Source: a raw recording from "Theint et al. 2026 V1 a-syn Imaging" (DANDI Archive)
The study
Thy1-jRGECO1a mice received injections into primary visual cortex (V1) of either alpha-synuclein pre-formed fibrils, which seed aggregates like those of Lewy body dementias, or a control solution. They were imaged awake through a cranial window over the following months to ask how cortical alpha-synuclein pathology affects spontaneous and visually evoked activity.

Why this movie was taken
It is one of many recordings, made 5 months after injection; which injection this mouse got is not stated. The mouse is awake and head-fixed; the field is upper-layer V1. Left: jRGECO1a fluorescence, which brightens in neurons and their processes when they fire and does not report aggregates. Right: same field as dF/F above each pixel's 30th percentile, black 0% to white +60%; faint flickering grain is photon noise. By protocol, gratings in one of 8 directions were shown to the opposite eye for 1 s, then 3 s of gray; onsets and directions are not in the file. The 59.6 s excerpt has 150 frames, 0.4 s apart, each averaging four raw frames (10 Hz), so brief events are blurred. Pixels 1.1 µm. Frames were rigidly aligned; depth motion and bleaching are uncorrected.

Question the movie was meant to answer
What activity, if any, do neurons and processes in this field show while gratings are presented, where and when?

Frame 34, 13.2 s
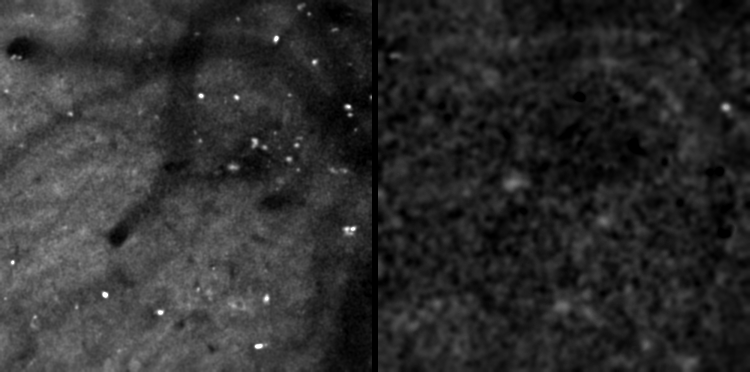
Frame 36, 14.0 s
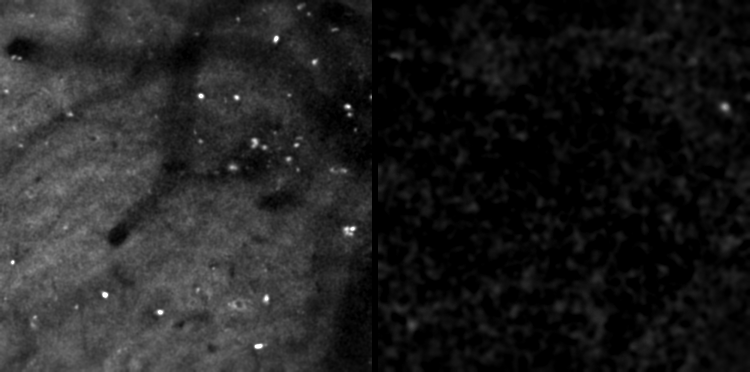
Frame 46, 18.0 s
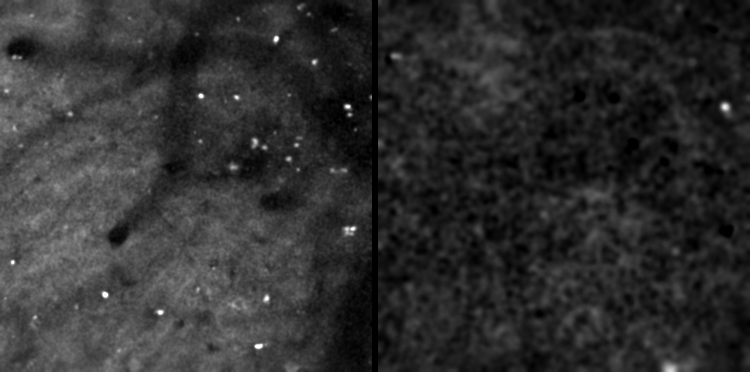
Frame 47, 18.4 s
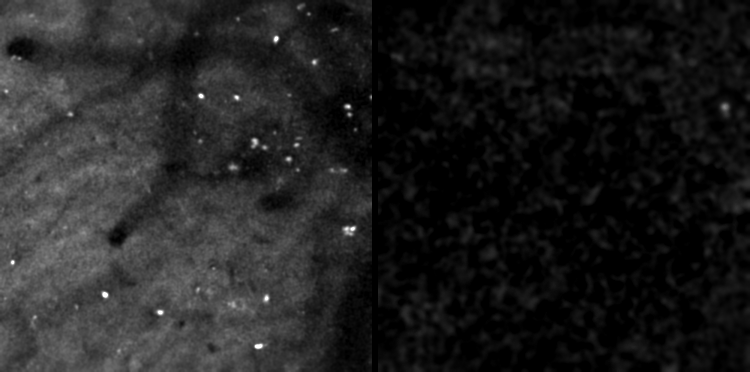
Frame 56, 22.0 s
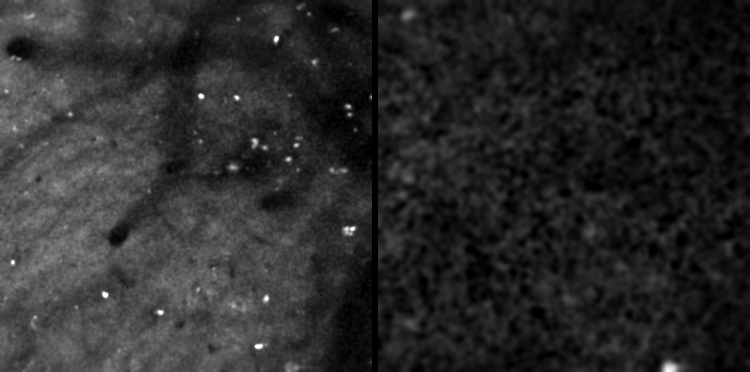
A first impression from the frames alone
The shared brightness changes seem to come in at least two kinds: lifts that spare the vessels and changes that outline them. Seen: at 32.4 s and 46.8 s the neuropil lifts while the vessel shadows stay comparatively dark. At 13.2 and 18.0 s the shadowed tissue rises by a larger fraction than open neuropil. At 16.8 s nearly all neuropil is below baseline, yet the large vessel and the field margin stay faintly above it, and 49.2 s has a similar margin-lit, neuropil-dark pattern. Inference: neuropil calcium should favour labelled tissue. An additive light offset should produce large fractional change in dark places and little in bright spots. A change in focus or vessel calibre should redraw vessel borders. Steady static spots exclude a proportional loss of light, but not an additive offset. More than one process may therefore share the trial-length rhythm.

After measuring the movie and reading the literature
A pulsing vessel shadow mixes with nerve activity
Brightness changes in this brain movie come from at least two sources: shared, probably neuronal, activity, and the shadow of one surface vessel, probably an artery, that tends to widen about 1.2 to 1.6 seconds after the surrounding tissue brightens.

Several tests the mechanism needs cannot be run: nothing labels arteries, there is no z-stack, and stimulus times and running are not recorded. What follows separates what is seen from what is inferred.

Seen: the shared brightness changes are not one thing. With display contrast undone, the reader's six frames behave as described, three of them only partly. At 32.4 s neuropil rises 11% and the large horizontal vessel 5%; at 18.0 s it is 8% against 15%. One pattern holds about 61% of the variance and is almost uniform in percent, as attenuated neuropil light would be. Two more reproduce between halves of the pixels at r above 0.99. A single component is refuted.

Seen: once neuropil is removed, the leftover signal outlines both edges of the horizontal vessel and fills the dark right margin. The vertical and diagonal vessel do not share it. A uniform light offset fits poorly, since one empty lumen hardly changed when the darkest tissue gained 12 units, though three of six dark sites did follow the margin. A gain change is excluded by steady spots.

Seen: in three of three segments of this one vessel, shadow width follows neuropil by 1.2 to 1.6 s (r=0.33 to 0.47), and subtracting the bias expected from flank brightness does not alter this. In two of three, the delayed darkening is deepest at both edges. Widening followed 8, 10 and 10 of 13 neuropil events, against 4 of 13 for the vertical vessel.

Against: regressing image-match and spot measures weakens the widths to p=0.01-0.05 and makes the residual lags non-significant, so some focus change is possible. A harsher bias model removed the effect, though it includes the vessel's own darkening. One segment lacks the two-edge signature, and the lag is partly tied to the 4 s rhythm.

Inferred: the vessel is a surface artery dilating after neuronal activity, about 70%; a calibre change of some cause, about 80%.

The pattern is clear in one of five other movies (another mouse), weak in one (same mouse, darkness) and absent in three, including one of the same mouse with two large vessels. No general claim about this dataset follows.

Hemodynamic occlusion during gratings in V1 is documented with GFP (PMC12119086), and awake pial arteries peak 1.3 to 2 s after a stimulus (PMC7481125). What is left is one more example, in a red calcium indicator. The source paper could not be read. The practical point is that dF/F near this vessel carries a delayed signal that is probably vascular; nothing here bears on alpha-synuclein.

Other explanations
1. Uniform stray light: coefficient on the margin residual near zero in 3 of 6 dark sites (vertical 0.07±0.08, diagonal 0.13±0.08, one lumen -0.04±0.09). Against this, 3 of 6 are positive (0.30, 0.53, 0.29) and at 50.0-50.4 s one gained 19 and 9 units, the vertical vessel about 6; the flat lumen gained 0.3-1.9. Uniform offset rejected as main cause; a small or local one remains. About 4%.
2. Laser or detector gain: spots slope 0.14, not 1. About 1%.
3. Focus or displacement: not excluded without a z-stack. Against: one vessel redrawn, the other not; in-plane shift SD 0.10-0.14 px. For: residual correlates with spot excess (-0.32, -0.43), and cleaning with such proxies weakens the result. About 13%.
4. Separate superficial axon activity in dim tissue: does not predict two-edge darkening. About 3%.
5. Processing: the right panel's per-pixel baseline inflates percentages in dim pixels, but the finding holds in rebuilt intensity and with clipped pixels removed (4561 of 5538 margin px, r=-0.43 at 1.6 s). Four-frame averaging limits lag precision to 0.4 s and cannot make a delay specific to one vessel. Whole-pixel alignment leaves small shifts, regressed above. The 60 s excerpt gives only 13 events. Scan-row timing (apparent lags up to about 0.1 s) is too short.

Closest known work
PMC12119086 (opened): nearest. Two-photon GFP imaging in awake mouse V1; full-field gratings (1-8 s) lowered apparent fluorescence, vessels dilated, vessel area or in-vessel fluorescence tracked the apparent signal, and some maps showed shadows of vessels just above the plane. Same: mechanism, area, stimulus, vessel-shaped maps. Left as new: only this example with jRGECO1a, where the vessel part is separated from calcium without stimulus times, and 1 of 2 measured vessels takes part. It cites Shen et al. 2012 for arteriole dilation darkening neurons beneath (not opened).
PMC7481125 (opened): awake pial arteries peak 1.3-2 s after onset of a 0.3 s whisker stimulus, mean 7.5% dilation. Same time scale; differs in OCT, presumably another area (whisker stimulus), and lag from stimulus rather than neuropil.
PMC10902105 and PMC6181368: seen in search only, not opened.

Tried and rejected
Per-frame slope/intercept regression (the reader's test): both vary, anticorrelated (r=-0.54), often low R2, so the intercept is not a clean light term. Fitted dip widths biased by neuropil gradients, replaced by half-depth crossings with separate flanks. Frozen-vessel control from locally smoothed data contains the vessel's own change; replaced by a flank-only version. Bright spots over dark tissue as a shading test: mixed signs, 12 spots. Peak-triggered widths: small and noisy. Phase-randomised surrogates scan all lags 0-3.2 s.

